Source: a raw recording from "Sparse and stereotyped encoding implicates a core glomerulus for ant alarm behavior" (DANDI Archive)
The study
The authors image odour-evoked calcium signals in the antennal lobe, the brain's first smell centre, of living clonal raider ants (Ooceraea biroi). They ask how alarm pheromones are represented across its glomeruli and how alike this is between individuals.

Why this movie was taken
It is one of many recordings in which an ant gets one odour (alarm pheromone, general odorant or paraffin oil control). Here 0.75% 6-methyl-5-hepten-2-one, an alarm pheromone, is given from 2.3 to 7.3 s. The ant is an adult female worker, 98-104 days old, with GCaMP6s in olfactory sensory neurons, whose axons end in the glomeruli; GCaMP6s brightens as calcium rises. Right antennal lobe, two-photon; nominally up is lateral and right is anterior, but the picture may be rotated or mirrored. Left panel: fluorescence, dim planes brightened. Right panel: rise over the first two volumes, black 0% or less to white +150%; falls are not shown. Both are maximum projections of 8 of 33 planes (35-140 µm deep, 15 µm apart), so depth is lost. 40 volumes, about 1.2 s apart, 0-47.18 s; 0.385 µm per pixel, each panel about 148 µm wide. Sideways shifts were cancelled; bleaching and depth drift were not, and movement can cause speckle, patches or bright edges on the right. The recording was not chosen for its content and may be uneventful.

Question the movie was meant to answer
Does calcium in the olfactory axons change around this odour, and if so where, when and for how long?

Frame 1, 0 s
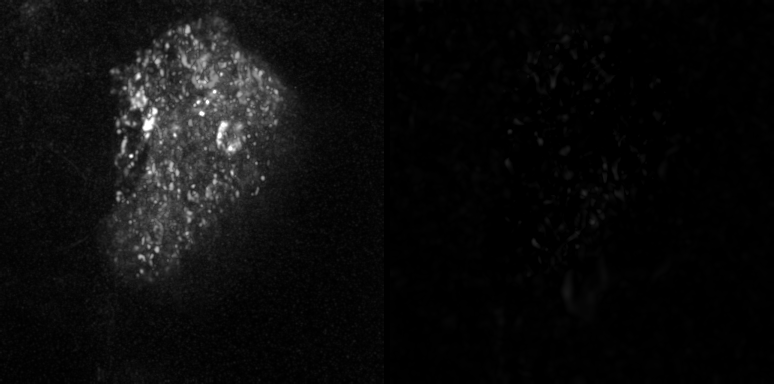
The olfactory sensory neurons of this ant are at rest, about 2 s before the alarm pheromone arrives. Their cell bodies sit in the antenna, and what we see are their axons and terminals in the antennal lobe. In insects generally, odorants open receptor-Orco channels in the antenna, and spikes travel down the axons and open calcium channels at the terminals. Neurons sharing a receptor usually converge on one glomerulus, so an odour becomes a spatial pattern; the clonal raider ant has about 500 glomeruli. Local interneurons and projection neurons, which process and relay that pattern, carry no GCaMP6s here.

Resting GCaMP6s already outlines the lobe as a densely speckled mass with a few brighter patches and one ring-like profile, possibly the axon-rich rim of a glomerulus. This brightness mixes sensor amount, axon density and resting calcium, so it does not identify active neurons. The change map shows only faint, scattered flecks, with no glomerulus-sized rise; since this volume is half of its own baseline, that is expected and cannot exclude steady spontaneous firing.

The experiment asks whether 6-methyl-5-hepten-2-one raises calcium in a few glomeruli or many, and whether that outlasts the 5 s pulse.

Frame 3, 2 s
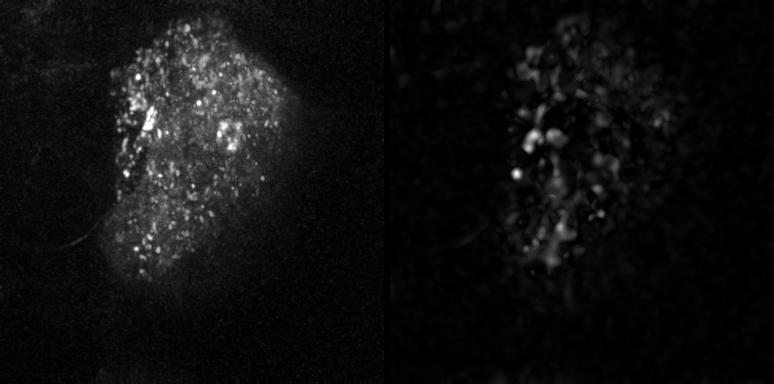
The lobe has just reached odour onset, but this volume cannot yet be read cleanly as an olfactory response. The axon terminals were quiet through the second baseline volume; now the change map shows many patches at once, the strongest along one flank of the lobe and several roughly 5-10 µm across, compact enough to be small glomeruli or parts of larger ones. If the pheromone has already reached the antenna, these could be terminals where arriving spikes are letting calcium in.

Tissue movement is at least as likely. The ring-like profile was an open crescent at 0 s; its bright arc has now split into lumps while its open side has partly filled. Speckles across the lobe have rearranged, and a thin fibre outside the lobe has become more distinct, so the brain has probably shifted in depth, bringing different axons into the sampled planes. Resting fluorescence shows no matching broad brightening, and the ring-like profile is no brighter than before. A real response should persist in the same glomeruli over the next volumes, whereas movement artefacts should change with position.

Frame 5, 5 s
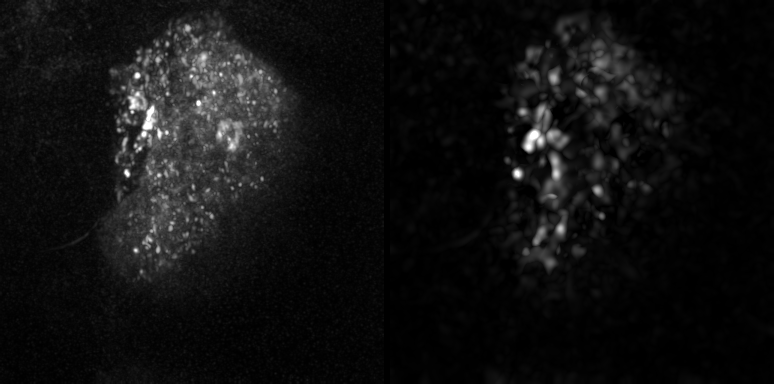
About halfway through the odour pulse, the olfactory axons show no clear, sustained calcium response. The flank patches fade one volume after onset, then return stronger in the same places, including a small isolated spot beside the lobe. Terminals driven by a steady odour would not be expected to drop out and recover like this, especially as GCaMP6s decays slowly. The lobe's appearance changes along with them: the speckles in its narrower half soften and the ring-like profile dims and blurs when the patches return. So the brain is probably rocking between depths, and persistence in place, which I had proposed as the mark of a real response, is not enough here.

The broader end of the lobe is the better candidate. Its weak, diffuse rise of about 10% holds while the flank dims, then roughly doubles as the flank returns, which could be modest calcium entry into several glomeruli but could also be the same shift. A compact mid-lobe patch about the size of a small glomerulus stands out in one volume and, although hardly weaker in the next, is lost among the patches that rise around it, so it is not yet convincing.

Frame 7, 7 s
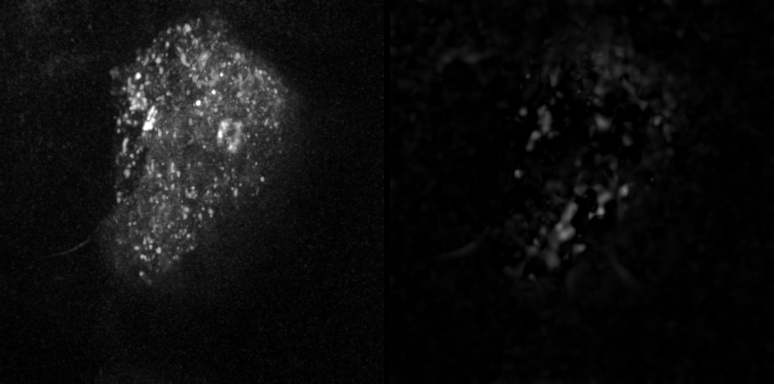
The olfactory axons still give no clear response to the pheromone. The flank patches hold almost unchanged into the next volume, then collapse in the last one, close to odour offset. Odour-driven calcium can fall when spiking stops or receptors adapt, but so steep a drop across so many sites within one volume would be fast for GCaMP6s. As they collapse, the ring-like profile sharpens a little, the speckles become crisper, and different patches appear in the lobe's narrower half. A shift in depth explains these together: the speckle pattern again resembles the starting volumes more closely, so the brain has probably moved back nearer its baseline position, perhaps through haemolymph pumping or muscle pull.

The broader-end rise, my better candidate earlier, now looks weaker, because it holds for one volume and then halves along with the flank. A faint remnant there could still be modest calcium entry, as could the mid-lobe patch that again stands out. The ring-like profile, now in much the same section as at the start, is no brighter than it was then. Nothing stands clear of the movement.

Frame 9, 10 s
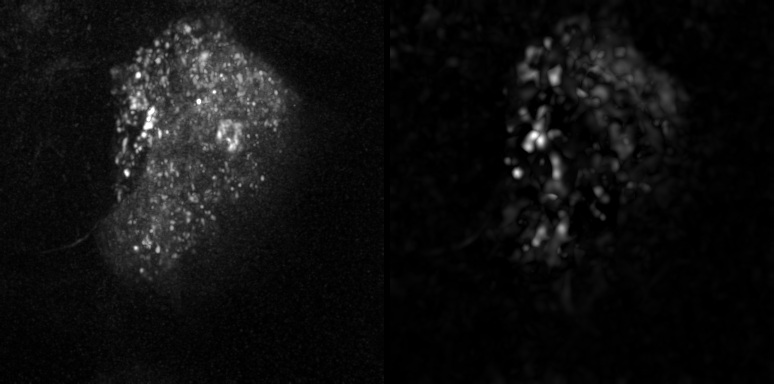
The pheromone pulse has ended, yet the olfactory axons rise again over two volumes, though less strongly and over less of the lobe than at 5-6 s. Terminals driven by the odour should be losing calcium by now, although lingering odour or an off-response, known in other insects, could delay that.

Movement explains most of the pattern better. The flank patches and the isolated spot beside the lobe regain their earlier arrangement over two volumes, while the elongated patches in the narrower half persist at first and then give way to others. The speckles and the rim of the ring-like profile soften again at the same time, so the brain is probably swinging between depths that expose different axons.

The diffuse rise at the broader end, which I had downgraded, also returns and spreads across that region. It has repeatedly risen and faded with the flank, so a shared shift in depth remains the simpler reading. The interior of the ring-like profile shows its strongest rise so far, about 20%. With the rim this soft, that could be a new section through it or the first calcium entering one glomerulus.

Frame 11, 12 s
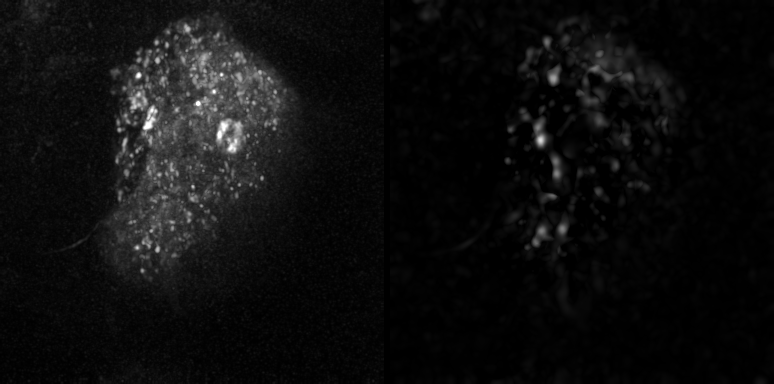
One glomerulus may now be taking up calcium while the rest of the lobe loses its late rise. The ring-like profile becomes nearly complete again, but it does not merely return to its starting appearance: in a section much like the first volumes it is about 6% brighter than at rest, while the lobe around it has faded by about 6%. At 7 s, in a similar section, it showed no such gain. The change map hardly shows this, because it suppresses small rises next to structures that were already bright. A depth offset could still contribute, so this needs to last.

Elsewhere the olfactory axons lose most of the late rise over about 2.4 s, leaving scattered sites raised. The loss is uneven. Part of the mid-flank cluster and the isolated spot beside the lobe drop sharply within one volume, too fast for ordinary GCaMP6s decay. A few compact flank sites and the elongated patches in the narrower half stay in place, dimming only modestly. The diffuse rise at the broader end fades more gradually and lingers along the outer margin, a slight separation from the flank that a drifting depth could also give.

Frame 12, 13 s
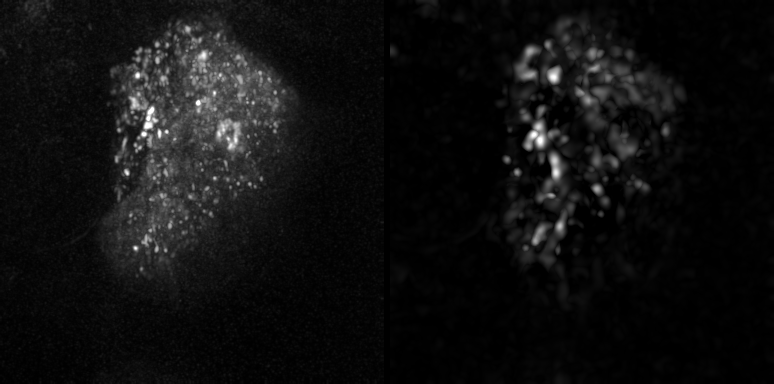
The olfactory axons brighten again across almost the whole lobe within one volume, about 6 s after the pheromone stopped, but this is probably another swing in depth rather than renewed calcium entry. The mid-flank cluster and the isolated spots beside it return in their earlier places. The broader end rises with them, so the slower fade I treated at 12 s as a slight separation from the flank now counts for little.

The ring-like profile is the most telling. Its rim breaks up and dims while the change map brightens in its middle, as expected if the planes now cut a hollow, axon-rimmed structure at a different level. The fibre outside the lobe fades at the same moment, although it need not share any odour input.

A delayed or off-response could be hidden in this rise, but a third return of much the same arrangement, the latest well after the odour, fits recurring movement better.

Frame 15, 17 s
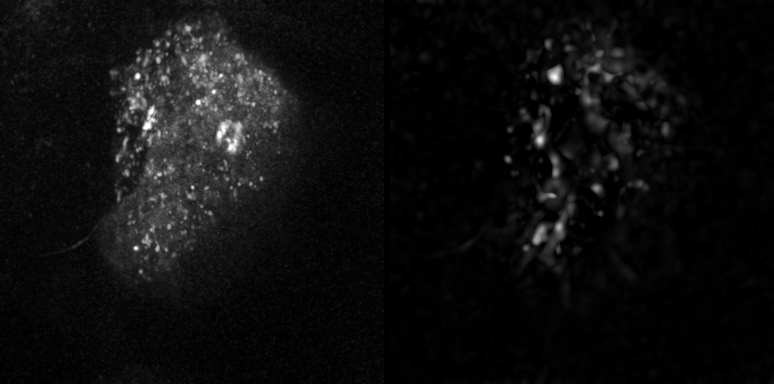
The olfactory axons hold their late rise, even strengthening it slightly, for about 2.4 s more and then lose most of it within one volume, roughly 10 s after the odour ended. While it holds, the flank clusters and the broader end stay raised together and the middle of the ring-like profile fills in further. At the collapse the fibre outside the lobe reappears and the speckles sharpen, so the brain has probably snapped back to another depth after a longer stay away. The fibre now even shows a faint rise over baseline, suggesting the return is not exact.

As the section returns, the rim of the ring-like profile closes and is again brighter than at rest, by about 7%, although the lobe around it has faded by 8%. That repeats the gain seen at 12 s, on the far side of a large swing, which favours lasting calcium in the terminals of this one glomerulus.

One compact flank patch barely dims, and the elongated patches in the narrower half also persist. A residual offset could explain both. Surviving the swing makes the compact patch worth following, but does not tie it to the pheromone.

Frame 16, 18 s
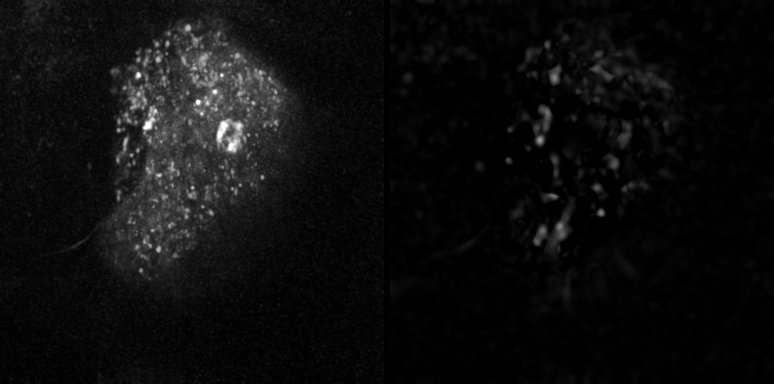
One glomerulus brightens while the rest of the lobe quietens, about 11 s after the odour ended. The ring-like profile closes into a nearly complete rim and is now about 14% brighter than at rest, although the lobe around it has faded by about 11%. Its section closely resembles the first volumes, so depth alone accounts for this poorly. Calcium has probably built up in the terminals of this glomerulus since the pulse, as a delayed and slow response. The change map shows little of it, since it suppresses small rises beside bright structures.

Elsewhere the axons lose most of what remained of the late rise. The compact flank patch that I singled out for surviving the last swing dims by more than half and shrinks to a narrower outline. Calcium clearing from one small glomerulus could give that loss in 1.2 s, even with GCaMP6s, but the diffuse rise in the middle of the lobe disappears with it, so the brain is more probably still settling back towards its starting depth. The curved mid-flank cluster and the elongated patches in the narrower half also weaken but keep their places, while a small spot near the lobe's middle brightens.

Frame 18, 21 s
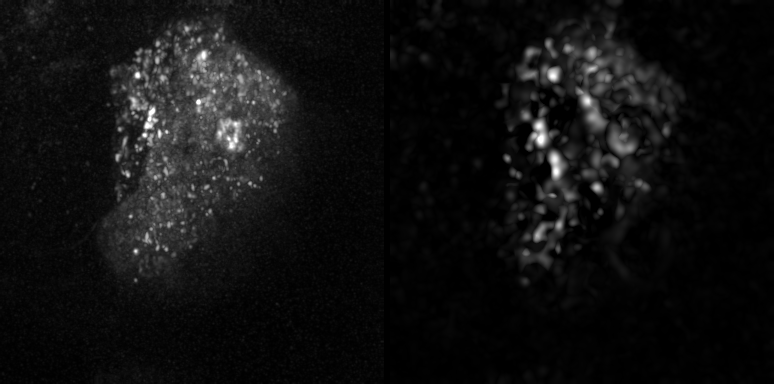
The olfactory axons rise again across the lobe over about 2.4 s, some 13 s after the odour ended, so the settling I described at 18 s was only a pause. The mid-flank cluster and an elongated site next to it brighten first, while the ring-like profile is still almost complete. One volume later the broader end and a streak beside that profile follow.

A flank that leads could mean calcium entering a few terminals before others. However, the fibre outside the lobe is already fading at that first step, and planes are scanned in turn, so a shift beginning partway through a volume could reach some depths first. By the second step the profile's rim has dimmed and broken up while its interior rises within a dark surround, and the elongated patches in the narrower half rearrange.

This is probably another swing in depth for most of the lobe. The ring-like glomerulus is the exception: even in this swing its total brightness stays slightly above rest, whereas comparable swings at 5-6 and 13-16 s pulled it below. That fits calcium still raised in its terminals beneath the movement.

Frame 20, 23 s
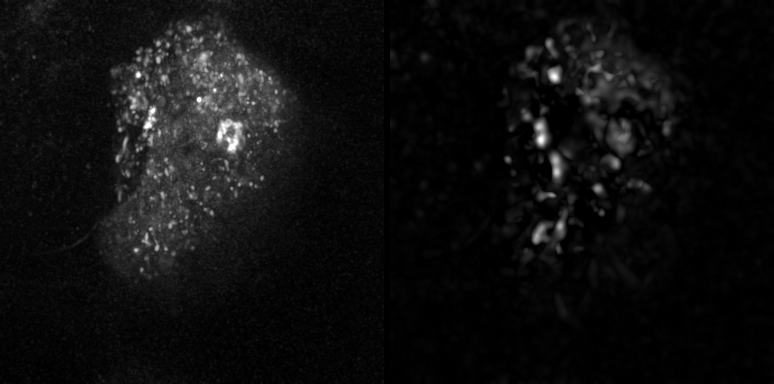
The olfactory axons lose the broad part of this rise over two volumes, about 15 s after the odour ended, while compact sites and one glomerulus stay raised. The streak beside the ring-like profile falls by about a third in each volume, and the broader end thins out slowly alongside it. That stepwise decline is slow enough for calcium clearing from terminals. But the fibre outside the lobe also reappears, so the brain is probably drifting back towards its starting depth more gradually than in earlier collapses.

The ring-like profile brightens as the others fade. Its rim closes, its interior stays raised, and it is now nearly 20% brighter than at rest in a lobe that has faded by about 10%. A returning section explains the closing rim, but not a glomerulus that outshines its baseline, so calcium in its terminals is probably still high.

The compact flank patch barely dims, the mid-flank cluster and the elongated site next to it lose about a third, and a hooked patch in the narrower half sharpens. The compact patch, which had faded by 18 s, has come back with the swing, so it probably follows position rather than a slow odour response.

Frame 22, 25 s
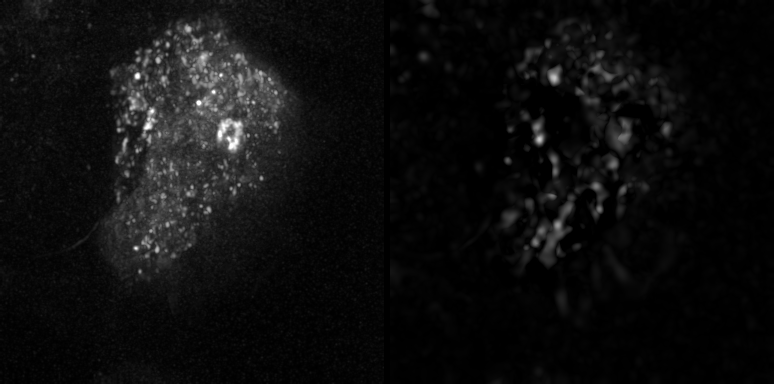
The ring-like glomerulus reaches its highest brightness of the recording so far, about 24% above rest at 24 s, while the axons around it lose signal. The lobe as a whole is about 9% dimmer than at the start, so the gain relative to its neighbours is about a third. One volume later it drops back partway, and a dark margin opens on one side of it in the change map, so part of the step is a change of section. The rise has nevertheless outlasted several swings, and calcium is probably still raised in its terminals about 18 s after the odour ended.

Along the flank, the mid-flank cluster and the elongated site next to it dim over two volumes, and the compact flank patch fades less. That pace alone would suit calcium clearing from terminals. The narrower half argues against a shared decay: its hooked patch first dims, then gives way to streaks and a broader patch near the fibre outside the lobe, which is itself slightly crisper. This half also gained different patches when the flank collapsed at 7 s, so the tissue has probably tilted or come back to a slightly different depth.

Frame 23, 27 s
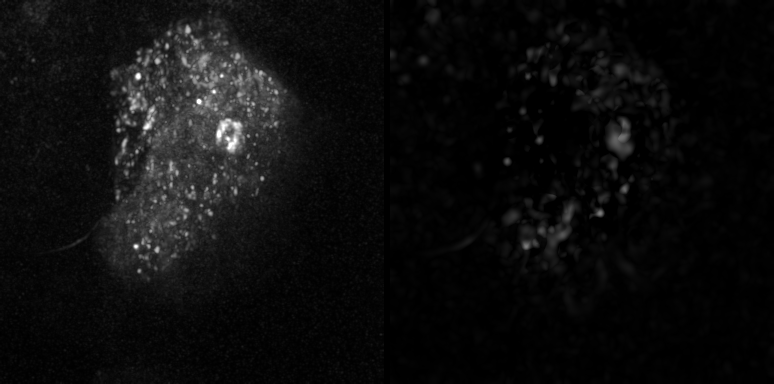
The olfactory axons lose nearly all of their remaining rise along the flank, about 20 s after the odour ended, and the ring-like glomerulus is left standing almost alone. The compact flank patch falls to a faint trace, the mid-flank cluster shrinks to small spots, and the narrower half dims but keeps part of its pattern. Since the fibre outside the lobe stays crisp and faintly raised, the brain is probably near its starting depth with a small offset. The flank's apparent persistence at 23 s therefore did not last.

The ring-like profile holds its rise while the flank fades, spreading from the interior into part of a bright, nearly closed rim. Its core is about 80% brighter than at rest and the whole profile about 15%, although the lobe around it has lost about 12%. In earlier swings the interior filled as the rim broke up; here both are bright together, as calcium entering the terminals of one glomerulus would do. A slight tilt of this hollow, axon-rimmed structure probably shapes the pattern, but explains the overall gain less well. A delayed, lasting response to the pheromone is now a serious possibility.

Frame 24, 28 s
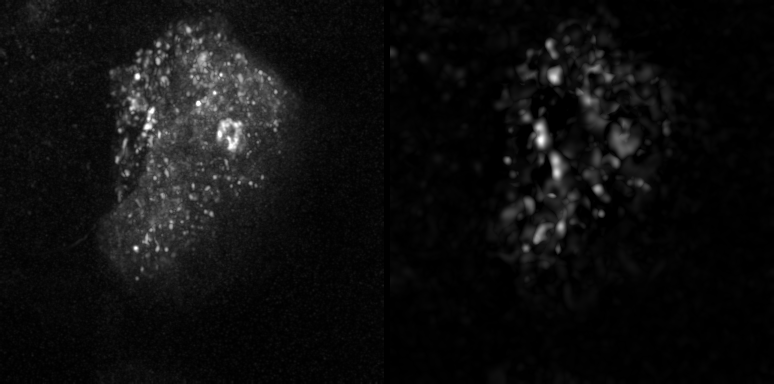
The olfactory axons brighten sharply along the flank within one volume, about 21 s after the odour ended, and the pattern again looks like the start of a depth swing. The mid-flank cluster and the elongated site next to it lead, as they did at 21 s, while the broader end rises only weakly. The compact flank patch returns from a faint trace. The fibre outside the lobe fades from view at the same time, and the patches in the narrower half rearrange. Spontaneous calcium entry could light a few terminals this quickly, but the repeated order and the fading fibre favour movement.

The ring-like glomerulus keeps its rise through the shift. In the change map the rise is about as strong as before but broader and heart-shaped within a dark surround, while the rim softens, so its section has changed. Its total brightness falls only slightly and stays about 10% above rest, whereas the swings at 5-6 s took it more than 10% below. Movement redraws its outline, but calcium in its terminals probably remains high.

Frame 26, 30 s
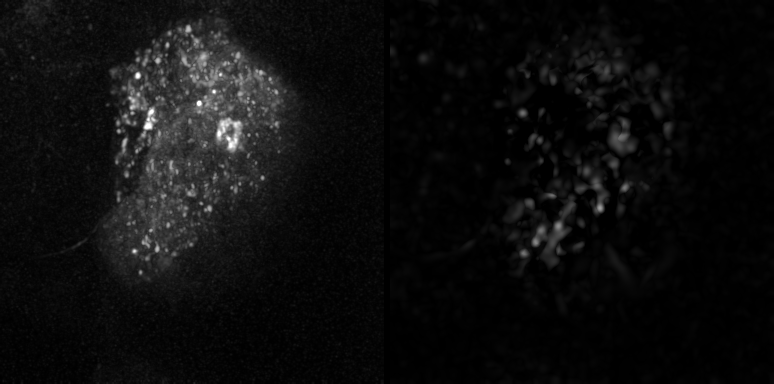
The olfactory axons lose the flank rise over about 2.4 s, roughly 23 s after the odour ended, so the swing that began at 28 s was brief. The mid-flank cluster and the elongated site next to it dim first, while the compact flank patch and the streak beside the ring-like profile hold for one volume and then almost vanish in the next. So complete a loss in 1.2 s is hard to explain by calcium clearing from terminals with GCaMP6s. As they vanish, the fibre outside the lobe reappears, slightly raised, and a branched patch forms in the narrower half, so the brain has probably returned near its starting depth with an offset.

The ring-like glomerulus keeps its rise through the return, again reaching from the interior into part of a bright rim, much as at 27 s. It has stayed about 7-10% brighter than at rest through the whole swing, while the lobe around it is about 10% dimmer. Its changing outline suits a residual tilt or depth offset, but its steady brightness suits sustained calcium better. Because the gain began only after the pulse, it can be a delayed response, though spontaneous activity is not excluded.

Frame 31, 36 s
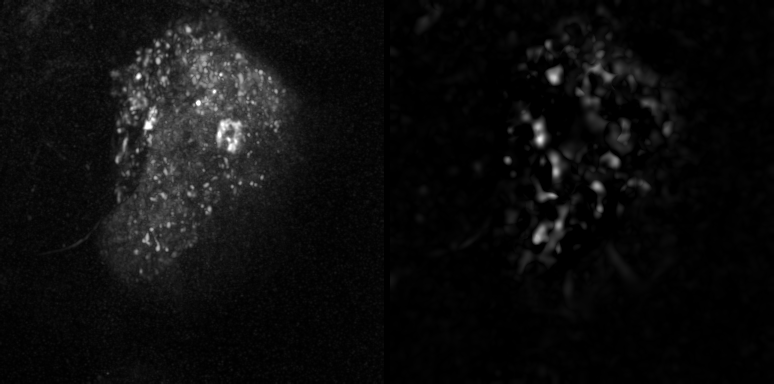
The olfactory axons flash along the flank twice, about 24 and 29 s after the odour ended, while the ring-like glomerulus stays bright throughout. In the first flash, the compact patch, mid-flank cluster and elongated site rise together and lose half or more of that rise in the next volume. The same arrangement has now returned, which favours recurring depth shifts over separate bouts of calcium entry. However, the fibre outside the lobe stays visible in both flashes, so its fading, which I leaned on at 21 and 28 s, is not a dependable sign of a swing.

The glomerulus's rise in the change map strengthens with the first flash, becomes a fuller disc about 12 µm across between the flashes, with a weak diffuse rise at the broader end, then roughly halves and turns patchy at the second. Its fluorescence does not follow these steps: it remains about 4-11% above rest in every volume, in a lobe about 12% dimmer than at the start. The changing disc is therefore mostly a changing section, laid over a calcium rise in this glomerulus that now probably outlasts the odour by nearly 30 s.

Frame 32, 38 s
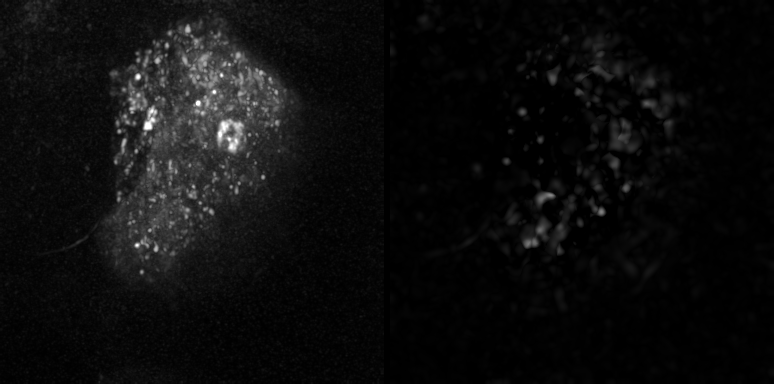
The olfactory axons lose the second flank rise within one volume, about 30 s after the odour ended, much as they lost the first. The mid-flank cluster shrinks to pinpoint spots, the elongated site next to it almost vanishes and the compact patch drops to a dim wedge. Calcium clearing from GCaMP6s-labelled terminals would rarely be so complete in 1.2 s. The fibre outside the lobe becomes slightly raised again, so the brain has probably swung back near its starting depth, with a small offset.

The ring-like glomerulus does not fall with the flank. Its rise keeps about the same strength, as an uneven disc inside a bright, nearly closed rim, and its fluorescence is still about 8% above rest in a lobe about 11% dimmer. It also rose with the flank in the flash at 31 s, so it neither follows nor simply opposes the flank. That independence suits a slower calcium rise in one set of terminals better than a second structure exposed by the same movement. A curved patch persists in the narrower half while its neighbours rearrange, again more like displacement than shared decay.

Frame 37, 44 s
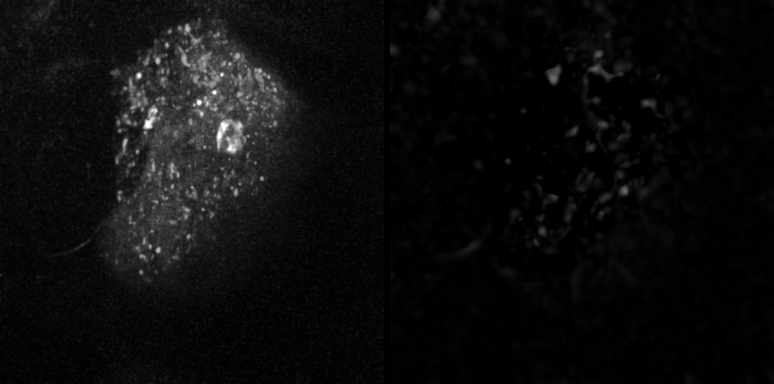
The olfactory axons flare once more across the lobe, about 31 s after the odour ended, then lose most of that rise within one volume and nearly all of it by the next. GCaMP6s in calcium-loaded terminals would rarely clear so completely so fast, so this is probably another brief depth swing. A weaker, patchier return follows. When it fades, the mid-flank cluster is lost but the compact flank patch stays, having almost vanished two volumes earlier. That on-off course suits a small structure moving in and out of a sampled plane better than lasting calcium.

The quiet volumes at 41-44 s give the clearest test of the ring-like glomerulus, because its section and the lobe's speckles again closely match the first volumes. Its interior disc has largely gone from the change map, so the rise there has weakened. Its rim, however, is still about 6-12% brighter than at the start, although bleaching and other losses have dimmed the rest of the lobe by about 15%. Relative to its neighbours the glomerulus is a quarter brighter than at rest, so some calcium rise has probably lasted more than half a minute after the pulse.

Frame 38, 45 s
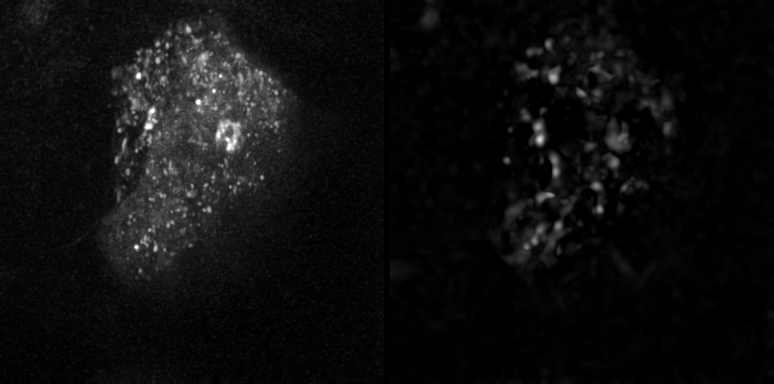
The olfactory axons rise again across the lobe within one volume, about 38 s after the odour ended, and another depth swing remains the likeliest cause. The mid-flank cluster and the elongated site next to it return from almost nothing in their earlier places, while the compact flank patch, which had stayed raised, brightens only modestly. The broader end rises weakly, and the patches in the narrower half are replaced by others.

The ring-like glomerulus regains a rise in its interior, now cup-shaped, while its rim softens and breaks up, as expected if the planes cut this hollow structure at another level. Its overall brightness falls a little, yet stays about 2% above rest in a lobe about 13% dimmer, so the slower gain that followed the odour is still there beneath the swing. The fibre outside the lobe also fades, which agrees but is weak evidence. So strong a return of the flank means bleaching alone cannot explain the preceding low. Nothing ties the flank's rise to the pheromone.

